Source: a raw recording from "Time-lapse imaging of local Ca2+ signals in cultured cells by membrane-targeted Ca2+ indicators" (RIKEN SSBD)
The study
Dissociated rat cultures were imaged without stimulation at 2 Hz for 2 min, using Ca2+ indicators anchored to the plasma membrane (Lck) or to the cytosolic face of the ER (OER). Four of the five recordings described show astrocytes; this one shows a neuron.

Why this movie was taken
The collection documents local Ca2+ imaging with targeted indicators; this is its neuronal, plasma-membrane example. A rat hippocampal neuron, 10 days in vitro, expresses Lck-GCaMP6f, which brightens with Ca2+ just beneath the membrane but can also detect Ca2+ diffusing from elsewhere. Both panels show the same field. Left, grey: lightly smoothed fluorescence at fixed contrast, not bleach-corrected. Right: smoothed dF/F (black-red-yellow-white, 0.03 to 0.37) against a running median of about 40 s; decreases and slow changes do not show, amplitudes are understated, fine speckle is noise, and small movements can give spots. Background was subtracted; there is no motion correction. 241 frames, 0 to 120.0 s, about 0.5 s apart. Pixel size is uncertain (0.229 µm listed, about 0.43 µm inferred). The recording was not selected for its content and may be uneventful.

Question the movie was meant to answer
Without stimulation, does near-membrane Ca2+ change in this neuron during the two minutes, and if so where, when and how far does any change extend?

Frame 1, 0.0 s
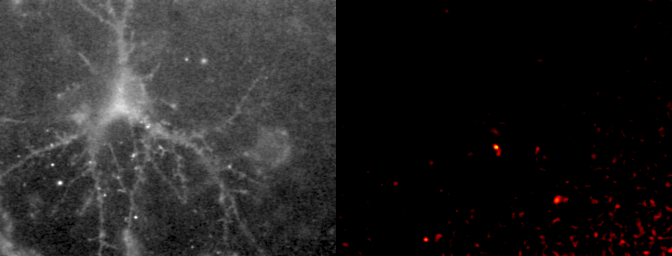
The system is a young hippocampal neuron whose soma gives rise to one thick dendrite on one side and several branching dendrites on the other. Short side protrusions, probably filopodia and immature spines, stud these branches, as expected at 10 days in vitro while synapses are forming. Neurons normally keep cytosolic Ca2+ near 100 nM with pumps and exchangers. Ca2+ enters through NMDA receptors at active synapses and through voltage-gated channels during spikes, and the ER can add more. The extent of a rise therefore hints at its cause: synaptic input can stay within a spine or short dendritic stretch, whereas back-propagating spikes tend to raise Ca2+ across the soma and many dendrites together. Lck-GCaMP6f reports this beneath the membrane, although sampling at 2 Hz blurs brief events.

At the start the neuron appears to be at rest overall: the soma and main dendrites show no dF/F rise, and their visible fluorescence mainly reflects indicator-bearing membrane and resting Ca2+. Small signals lie on the dendrite leaving the soma's lower flank and farther along that arbor. They could be local Ca2+ rises, but the proximal one sits among bright puncta whose movement could mimic one, and a single frame cannot decide. The scattered speckle where baseline is dim is probably noise.

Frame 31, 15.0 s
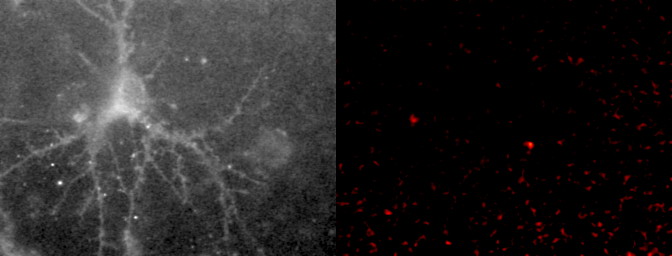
The neuron shows brief, scattered near-membrane Ca2+ signals while the soma and thick dendrites stay quiet, so there is no sign of a cell-wide, spike-driven rise. The far-arbor site noted at the start falls silent, flares once in the same place at 2.5 s and is nearly gone by 3.0 s, brightening in raw fluorescence too. A spot on the upper-right branch follows at 3.0 s, and a twig beside the lower-left dendrite is strong at 3.5 to 4.0 s. After near silence at 5.5 to 6.0 s, the strongest rise so far occupies the distal right dendrite from 6.5 to 7.5 s, and a thin process beside the upper dendrite brightens weakly along part of its length at 7.5 s. The central side branch flares at 9.0 to 9.5 s and the distal central lower dendrite around 10 s. No spreading front links these sites.

This pattern fits independent synaptic inputs, probably Ca2+ entry through NMDA receptors or local voltage-gated channels, perhaps with ER release. The proximal site among the puncta reappears at 7.5 to 8.5 s; the field does not shift, so repeated input is likelier than motion. A bright spot lying off the main dendrites at 2.0 and 7.5 s cannot be assigned to this cell.

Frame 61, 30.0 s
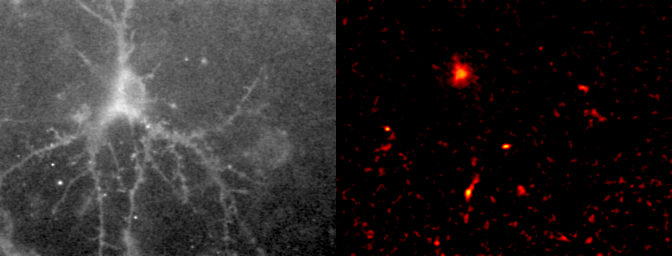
The neuron's Ca2+ activity now reaches the base of the thick upper dendrite, where it joins the soma. A weak, rounded rise holds there from 27.0 to 28.5 s, then climbs within a second to a peak at 29.5 s, about a third above baseline, and is already falling at 30.0 s. The rest of the soma and the upper dendrite stay near baseline. A spike-driven rise would probably peak at once and be much wider, so local ER release, perhaps through IP3 receptors and growing from a small early leak, is a reasonable guess. Its blurred outline also allows a contribution from a process above or below this cell.

The arbors continue their brief, independent signals. A right side branch is active from 18.5 to 21.0 s and again at 25.0 s, the thin process beside the upper dendrite flares at 20.5 to 21.0 s, and a small branch nearer the soma lights at 17.5, 19.5 and 25.0 s. The largest dendritic rise takes in a stretch of the right dendrite at 27.0 s and has mostly faded by 28.5 s, while a spot on a nearby side branch outlasts it. Part of the central lower dendrite is active at 30.0 s. Such recurrence in place suggests repeated input at the same synapses.

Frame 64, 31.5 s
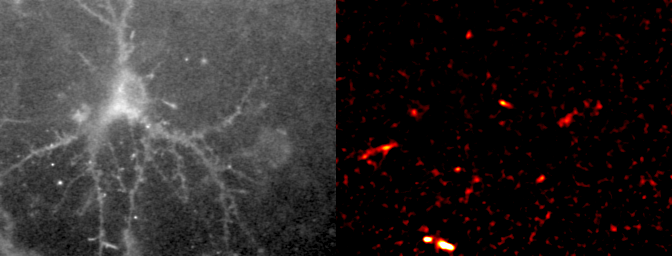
The neuron disperses and clears the Ca2+ rise at the base of its upper dendrite. From the peak at 29.5 s the rise falls to less than half by 30.5 s. At 31.0 s about 12% remains at the dendrite base, while the soma below is faintly raised by 5 to 7%. By 31.5 s both are near 5%, little above noise. The fall at the source as a weak rise appears across the soma suggests diffusion and dilution followed by pumping, and favours a source inside this cell, perhaps the ER, though a faint separate somatic rise is possible.

Activity is also strong in the dendrites. On the distal lower-left dendrite, a protrusion on one side brightens strongly at 31.0 s, joined at 31.5 s by one on the opposite side. The shaft between them stays lower, which fits synaptic Ca2+ entry confined to protrusions, although a thin process crossing the dendrite could look the same. The left dendrite behaves differently: a short stretch active at 31.0 s lengthens away from the soma by 31.5 s, so its shaft is involved, probably through clustered inputs, local channels or ER release. A stretch of the upper-right branch and a thin process beside the soma also rise. The soma's change is far too weak and slow for an obvious cell-wide spike.

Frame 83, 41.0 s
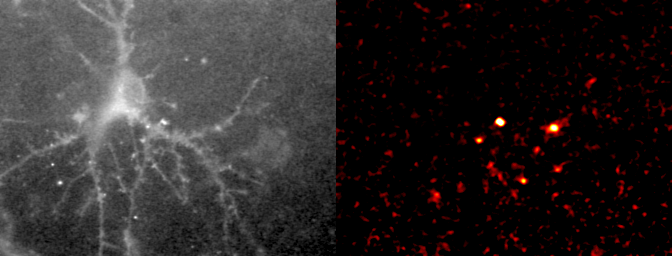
The neuron briefly links neighbouring protrusions through their shaft, then lets them act separately. On the distal lower-left dendrite, the shaft between the opposed protrusions fills at 32.0 s while both are bright, so Ca2+ is not confined to the protrusions; most of this is gone by 33.0 s. The left protrusion is then active almost continuously from 33.5 to 37.0 s, the shaft beside the other side lights without it at 38.0 to 38.5 s, and the right protrusion alone at 40.0 s. That alternation fits separate synaptic inputs that can at times recruit the shaft.

A protrusion beside the proximal right dendrite, silent until now, rises at 32.0 s, is strong from 33.0 to 35.5 s, is absent from 36.0 to 39.5 s and returns in place at 40.0 to 41.0 s. It brightens in raw fluorescence too, so repeated Ca2+ entry is likely. It is distinct from the proximal twig active at the start, which rises separately at 33.5 s.

After a lull at 39.5 s, a focus appears on the upper-right branch at 40.5 s, with weaker signal along the shaft, and several right-arbor sites are active at 41.0 s. Inputs arriving close together, by shared drive or chance, could explain this; the quiet soma argues against a cell-wide spike.

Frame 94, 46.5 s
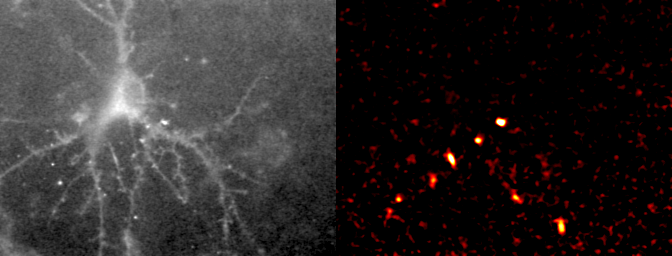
The neuron continues with many small, independent Ca2+ rises, now including a thin process below the soma that is active along a short length. It rises at 43.0 to 44.0 s, weakens at 44.5 s, is strong at 45.0 s, weak at 45.5 s and strong again by 46.5 s. This flicker fits repeated input or repeated local channel opening.

Activity changes place within single branches. On the upper-right branch, the focus fades and more distal sites strengthen at 42.0 s; one was already weakly active, so independent inputs fit better than a wave. The central side branch is active at its tip from 43.0 to 44.0 s, then mainly nearer its base at 44.5 s. Neighbouring sites on the distal right dendrite take turns.

The protrusion beside the proximal right dendrite is silent from 42.0 to 45.5 s, then flares in place at 46.5 s. Isolated bright puncta elsewhere stay quiet, arguing against whole-field movement and favouring Ca2+. The soma as a whole rises faintly, by about 5%, at 45.5 to 46.0 s and stays slightly raised at 46.5 s, while the upper dendrite and the empty field change little. A weak somatic Ca2+ rise is possible, but it is near the noise and far from an obvious cell-wide spike.

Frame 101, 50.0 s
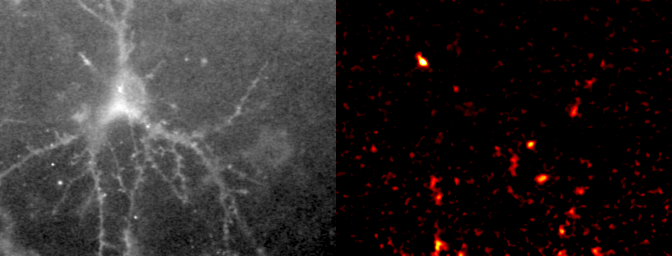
The neuron produces a second local rise in its soma and sustains some dendritic signals for longer, though none becomes cell-wide. A rounded patch appears at the lower soma, where the right dendrite leaves, at 48.0 s, peaks at 48.5 s about a quarter above baseline, halves by 49.0 s and is nearly gone by 49.5 s. Like the earlier rise at the base of the upper dendrite it is diffuse and leaves the rest of the soma low, so local ER release is plausible. The neighbouring blurred body does not clearly follow, which weakens a focus shift.

The protrusion beside the proximal right dendrite stays strong from 46.5 to 48.0 s, weakens in place by 49.0 s and is gone by 50.0 s. That outlasts a single brief input, suggesting repeated entry or ER release. By contrast, the thin process below the soma is silent by 47.0 s.

On the lower-left dendrite, a site already weakly active strengthens at 48.0 s, and the signal extends away from the soma by 49.0 to 49.5 s before fading. This could be diffusion, local ER release or recruitment of neighbouring inputs. A separate site farther out strengthens at 49.5 s, the distal right dendrite is strong from 49.0 to 49.5 s, and the thin process beside the upper dendrite reactivates at 49.5 to 50.0 s.

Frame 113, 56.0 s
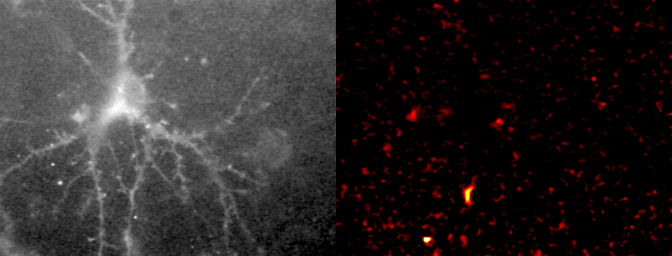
The neuron drops back to sparse, brief signals, then recruits a length of dendrite at the end. The thin process beside the upper dendrite, strong at 50.0 s, is nearly silent by 51.0 s, and most distal sites quieten with it, although the distal left protrusion flares at 51.5 s.

Several sites then recur in place. The protrusion beside the proximal right dendrite is active from 52.0 to 53.0 s, absent at 54.0 s, and weakly back from 55.0 to 56.0 s. A spot on a side branch off the lower-left dendrite lasts from 53.0 to 54.0 s, when a short tail points toward the parent dendrite, perhaps limited Ca2+ spread. The junction of a right side branch rises at 54.0 s and lingers weakly at 55.0 s.

At 55.5 s the central lower dendrite brightens within one sampling interval, with a rise elongated along its shaft that is already weaker at 56.0 s. This fits clustered inputs or local channels, perhaps with ER release. The distal left protrusion lights too, after signal near its shaft at 55.0 s. A faint patch on the blurred cluster beside the soma is close to its usual fluctuation; no cell-wide spike is evident.

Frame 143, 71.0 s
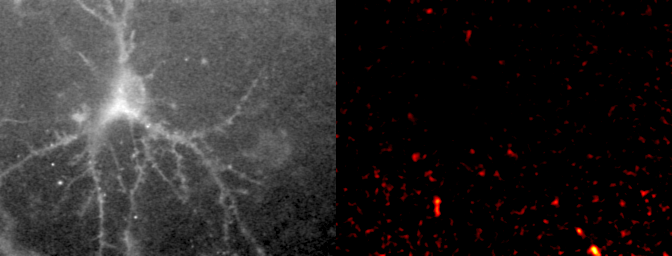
The neuron activates several compartments in turn, then its soma locally. At 57.0 s the thin process beside the upper dendrite and the one below the soma flare together. A stretch of right dendrite just past its branch point is strong at 59.5 to 60.0 s. As it fades by 61.0 s, the central side branch is active near its tip, with a narrow signal running back toward its parent, and a right side branch rises. The left lower soma then brightens as a rounded patch, faint at 61.0 s, peaking at 61.5 s at about 16% and fading by 63.0 s. It resembles the earlier somatic patches, so local ER release is plausible; a spike would probably involve the whole soma at once.

Activity then moves between places: a stretch of the upper-right branch, strong at 63.0 to 63.5 s, with the distal left protrusion; a short process on the upper side of the soma at 65.0 to 66.0 s; the left and distal right dendrites around 68.0 s; and stretches of lower-left and distal right dendrite at 70.5 to 71.0 s. The left protrusion keeps recurring, favouring a repeatedly active synapse. A spot at the start of the right arbor, seen at 58.5 s, returns at 68.5 s, as does signal along the central side branch, suggesting shaft involvement through local channels or ER release.

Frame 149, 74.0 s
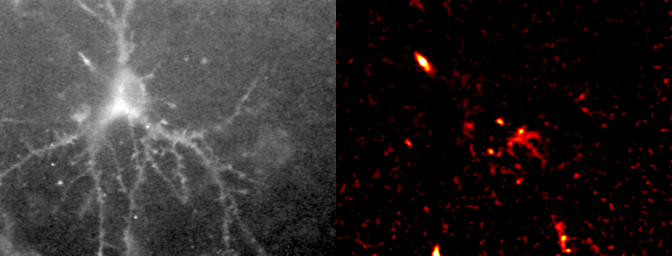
The neuron now recruits a length of right dendritic shaft, the clearest extended signal so far. A weak patch on the right dendrite at 71.5 s lengthens by 72.0 s. By 72.5 s it runs back toward the soma and out to a side branch, then fades at 73.0 s and is gone by 73.5 s. This growth over about a second suggests Ca2+ spreading or successive recruitment of inputs, probably with local channels or ER release. A dendritic spike should fill the shaft faster, although 2 Hz sampling cannot exclude one.

The central side branch flares before this, at 71.5 s, and weakens as the shaft signal builds. The thin process beside the upper dendrite stays strong from 73.0 to 74.0 s, outlasting a single brief input.

At 74.0 s the proximal right arbor rises around its branch point, with separate nearby spots; one protrusion was also active at 72.0 s. The soma shows only a faint patch, so no cell-wide spike is evident.

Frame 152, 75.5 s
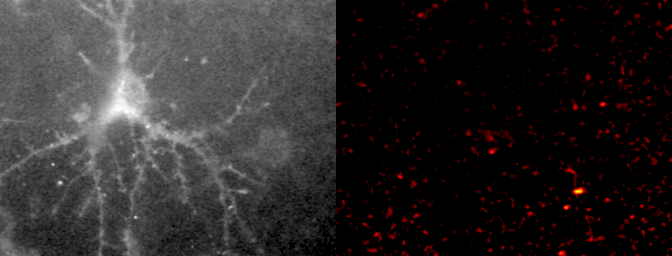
The neuron briefly extends the rise at the proximal branch point, then clears it within about a second. At 74.5 s the signal reaches a little farther along the outgoing dendrites and back toward the soma, while the central side branch lights as separate patches. By 75.0 s only weak fragments remain, and by 75.5 s almost nothing. This fits shared input to neighbouring branches, or local channel opening or ER release with limited spread, followed by dilution, buffering and pumping. The soma shows only faint patches that vanish by 75.5 s, again arguing against a strong cell-wide spike.

Nearby sites follow their own timing. Close to the soma, the protrusion beside the proximal right dendrite peaks at 74.5 s and fades, while two neighbouring spots appear to take turns, suggesting separate inputs. The thin process beside the upper dendrite falls to about half by 74.5 s, holds there at 75.0 s and is silent by 75.5 s; the pause suggests some continuing entry. As the distal right shaft quietens, a right side branch lights at 75.0 s and stays active at 75.5 s, brightening in raw fluorescence too, so Ca2+ entry there is probably fresh.

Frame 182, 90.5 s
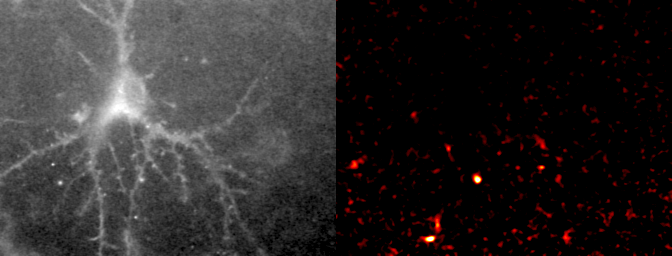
The neuron returns to scattered Ca2+ entry, then recruits a long stretch of the distal lower-left dendrite. The right side branch stays active until 79.0 s and is weaker at 80.0 to 80.5 s. That far outlasts GCaMP6f's Ca2+ unbinding, with a half-time near 0.35 s in vitro [PMC5812234], so entry is prolonged or repeated. Its strongest partner is the protrusion beside the proximal right dendrite, bright from 77.0 to 78.5 s in raw fluorescence too and gone by 80.5 s; a thin process beside the soma joins at 78.5 to 79.5 s.

After near silence at 83.0 s, with only the blurred cluster beside the soma bright, the distal left protrusion and adjoining shaft light at 83.5 s. By 84.0 s the shaft is active to the edge of the field, at least 10 to 20 µm depending on pixel size. At 84.5 s the protrusion has faded while the shaft persists; by 85.5 s the shaft is clear. Synaptic entry amplified by local channels or ER release fits; the soma stays near baseline. This is the longest dendritic rise so far, and sampling cannot show where it began.

The central side-branch region shows a chain of patches at 85.5 s. By 90.5 s a compact site on the central lower dendrite and the same left protrusion dominate, the protrusion outshining its shaft.

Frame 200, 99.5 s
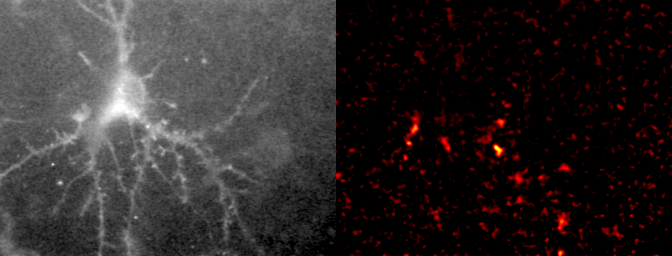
The neuron moves from isolated, spine-sized Ca2+ rises to broader recruitment of its proximal right arbor, without a clear cell-wide spike. The compact site on the central lower dendrite stays active until 92.0 s and is almost gone by 93.5 s; with its start before 91.0 s, this suggests repeated entry or prolonged release. At 95.0 s nearly everything is quiet except one compact site nearer the soma on a central branch, brighter in raw fluorescence too, as expected for a single active synapse.

At 96.0 to 96.5 s the soma and upper dendrite rise faintly together, by about 3 to 6%. A strong focus near the right branch point accompanies weaker signal along the shaft toward the soma at 96.5 s. This is the nearest approach to a shared rise, but it is little above noise and the far dendrites do not clearly join, so a spike cannot be inferred.

By 98.0 s the focus is gone and an elongated rise occupies a central branch, while the upper-right branch is weakly active separately. Clustered inputs with local channels or ER release could explain this; the sampling cannot show whether Ca2+ spread between them. By 99.5 s the elongated rise has broken into spots, and the blurred cluster beside the soma is active again while the soma shows only faint patches.

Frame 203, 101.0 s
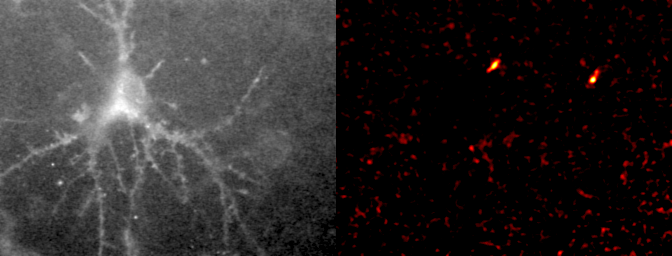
The neuron lets the scattered activity around its proximal arbors fade, then shows two strong, separate rises at 101.0 s. One runs along a short process on the upper side of the soma, weakly active around 97.0 s; the other is near the end of the upper-right branch. Both brighten in raw fluorescence, and neither was clearly active at 100.5 s, so Ca2+ rose within one sampling interval. The soma and intervening dendrite show no connecting signal, so two separate inputs fit better than a spike or spreading wave. They could share a presynaptic drive, but with a new rise starting somewhere in most half-seconds, two coinciding by chance is unremarkable.

Before this, the protrusion beside the proximal right dendrite is active at 99.5 s, drops out at 100.0 s, returns slightly brighter in place at 100.5 s and is gone by 101.0 s. Such flicker in a steady field suggests repeated synaptic entry. A short stretch of thin process below the soma instead stays active from 99.5 to 100.5 s, suggesting prolonged entry or ER release. The blurred cluster beside the soma quietens independently.

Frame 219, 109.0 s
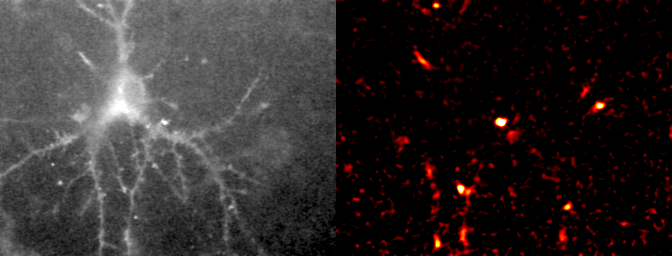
The neuron moves from a small cluster of inputs on its right arbor, through a lull, to its most widely distributed activity yet. The paired rises seen at 101.0 s are weak at 101.5 s and nearly gone by 102.5 s, when a side-branch junction on the right dendrite is bright. This junction stays strong at 103.5 s, joined by a right side branch, the central side branch's tip and two sites nearer the soma. The junction is weak by 105.0 s, but a thin process just below the soma remains strong, so each site clears Ca2+ on its own schedule. By 106.5 s little but the blurred cluster is active.

Activity then builds in steps: the distal right dendrite at 107.5 s, the central lower dendrite at 108.0 s and the thin process beside the upper dendrite at 108.5 s. Several more sites flare at 109.0 s across the lower and right arbors, including a very bright protrusion beside the proximal right dendrite. Isolated puncta stay quiet, favouring Ca2+ over movement, and the soma stays near baseline, arguing against a back-propagating spike. A period of raised network input could explain this build-up, but the sites do not start together, and this many active at once is no more than independent timing would sometimes give.

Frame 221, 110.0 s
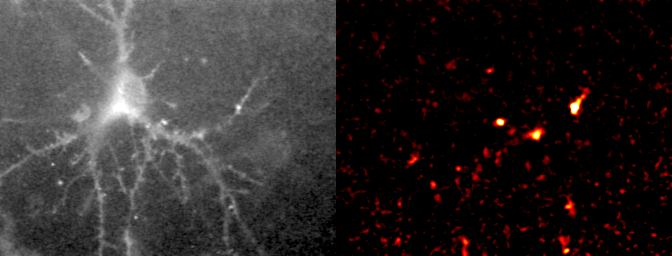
The neuron clears most of its widespread activity within half a second, then raises Ca2+ again at a few right-arbor sites. By 109.5 s many sites are weak or silent, which fits brief synaptic entry followed by rapid dilution and pumping. The protrusion beside the proximal right dendrite dims but stays active and brightens again at 110.0 s, suggesting renewed entry. A faint patch on the adjacent shaft persists as the protrusion dims, then weakens as it recovers, so simple spillover from the protrusion does not explain it well.

At 110.0 s the upper-right branch has two strong rises, one near its base and one midway along. Both arise within one sampling interval. The midway rise also brightens in raw fluorescence and extends outward to a site weakly active at 109.0 s. The shaft between the two stays quiet, favouring coincident or clustered inputs, probably amplified by local channels, over a continuous wave. The soma remains near baseline, again arguing against a cell-wide spike.

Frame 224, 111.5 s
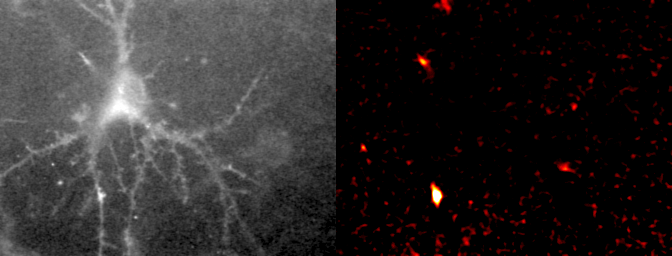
The neuron lets Ca2+ extend a short way along one thin branch, clears it, and starts fresh local rises elsewhere. On the upper-right branch, the midway focus dims by 110.5 s while the shaft just beyond it strengthens, and both decline at 111.0 s and nearly vanish by 111.5 s. This outward shift fits limited diffusion or brief recruitment of channels or ER release, followed by pumping, although a separate distal input is possible. The branch-base rise and the protrusion beside the proximal right dendrite fade in place.

The thin process beside the upper dendrite flares at 111.0 s and weakens at 111.5 s, leaving a faint tail toward the soma that suggests some spread. At 111.5 s a very strong rise, bright in raw fluorescence too, takes in a stretch of lower-left dendrite and probably an adjoining protrusion. A weaker rise nearby at 110.5 s had gone by 111.0 s, so this is probably renewed synaptic entry amplified locally. The soma stays near baseline, so these are not cell-wide spike responses.

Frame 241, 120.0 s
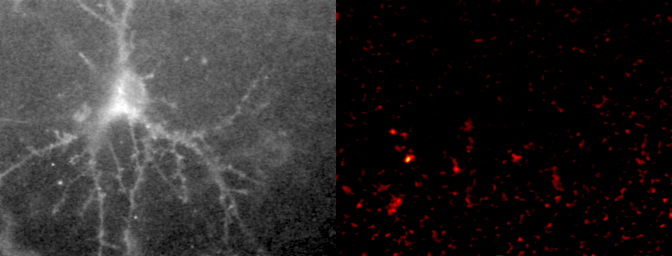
The neuron ends as it began, with local, asynchronous Ca2+ rises over a quiet soma. The strong lower-left rise weakens in place by 113.0 s, leaves a faint stretch of shaft at 114.5 s and is gone by 116.0 s. This clearance takes longer than that of many earlier sites, perhaps because of a larger Ca2+ load, further entry or ER release.

Two sites beside the left dendrite are active at 114.5 s, the stronger brightening in raw fluorescence too; both return at 120.0 s with their relative strengths reversed, favouring separate synapses. The protrusion beside the proximal right dendrite is active at 116.0 and 117.0 s, then silent by 118.5 s, while the thin process beside the upper dendrite flares again at 117.0 s.

Near-membrane Ca2+ therefore changes repeatedly without stimulation, mostly at protrusions, thin processes and short dendritic stretches. Synaptic input, sometimes amplified locally, is the likeliest cause, though unproven without blockers; no clear cell-wide spike was seen in the moments sampled.

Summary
The neuron receives Ca2+ through many small membrane domains and clears it locally, probably by dilution, buffering and pumping. Protrusions, thin processes and short dendritic stretches repeatedly brighten and fade over the two minutes. Most rises last 0.5 to 2.5 s, the briefest no longer than the sampling and indicator allow, and a few last 4 s or more. Synaptic entry is the likeliest source, with local channels or ER release probably extending some rises. In older rat hippocampal cultures, spontaneous glutamate release alone gives spine-confined NMDA-receptor Ca2+ transients [PMC6541874].

Larger events punctuate this. The soma shows three rounded local rises: at the base of the upper dendrite from about 27 to 31 s, peaking at 29.5 s; where the right dendrite leaves at 48 to 49 s; and at its left lower part at 61 to 62 s. A right dendritic shaft signal lengthens from 71.5 to 72.5 s, the proximal right branch point rises at 74.0 to 74.5 s, and the distal lower-left shaft fills at 84.0 s. Activity builds from 107.5 s to its widest at 109.0 s, followed by a strong upper-right rise at 110.0 s and a lower-left rise at 111.5 s. Lulls intervene, and scattered activity continues at 120.0 s.

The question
Yes: near-membrane Ca2+ changes without stimulation, repeatedly and mostly in dendrites. The movie answers where and when clearly for strong events, but extent and cause only partly. Most rises stay at a protrusion or short stretch. The farthest are along the right shaft at 72.5 s and the distal lower-left shaft at 84.0 s, each about 10 to 20 µm depending on pixel size; the second is cut off by the field edge. No clear cell-wide rise appears. Faint somatic rises of about 3 to 6%, at 45.5 to 46.0 s and, with the upper dendrite, at 96.0 to 96.5 s, are too near the noise to call spikes. The field does not drift sideways, so movement explains few strong spots. Resting fluorescence of the soma climbs by about a third, mostly in the first minute; Ca2+, focus and indicator photophysics cannot be separated for this slow change.

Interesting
The three somatic rises occupy different places and are rounder and more diffuse than the dendritic ones. The first grows in two steps, and a faint rise appears across the soma as it fades. They could be ER-release sites, though overlapping processes remain possible; confidence is low to moderate. Imaging an ER-anchored indicator in a second colour, optical sectioning, and IP3-receptor block or store depletion would test this.

The protrusion beside the proximal right dendrite is silent until 32 s, then active in about 13 episodes by 117 s. That is several times the roughly two per minute reported for spontaneous release at single spines in those older cultures, recorded with spikes blocked [PMC6541874]. A presynaptic partner that began firing could explain it; I am confident of the recurrence, not of the cause. TTX and NMDA-receptor block would separate the possibilities. The thin process beside the upper dendrite also recurs, near 20.5, 50, 57, 73 to 75, 79.5, 108.5, 111 and 117 s, but may be a filopodium, an axon or another cell; tracing and synaptic markers would help.

The coincident rises at 101.0 and 109.0 s look like network bursts, yet no more sites are active together than independent timing would give. Activity overall is slightly more bunched than chance, so weak shared drive is possible; confidence is low. Faster imaging with somatic patch recording would test it.

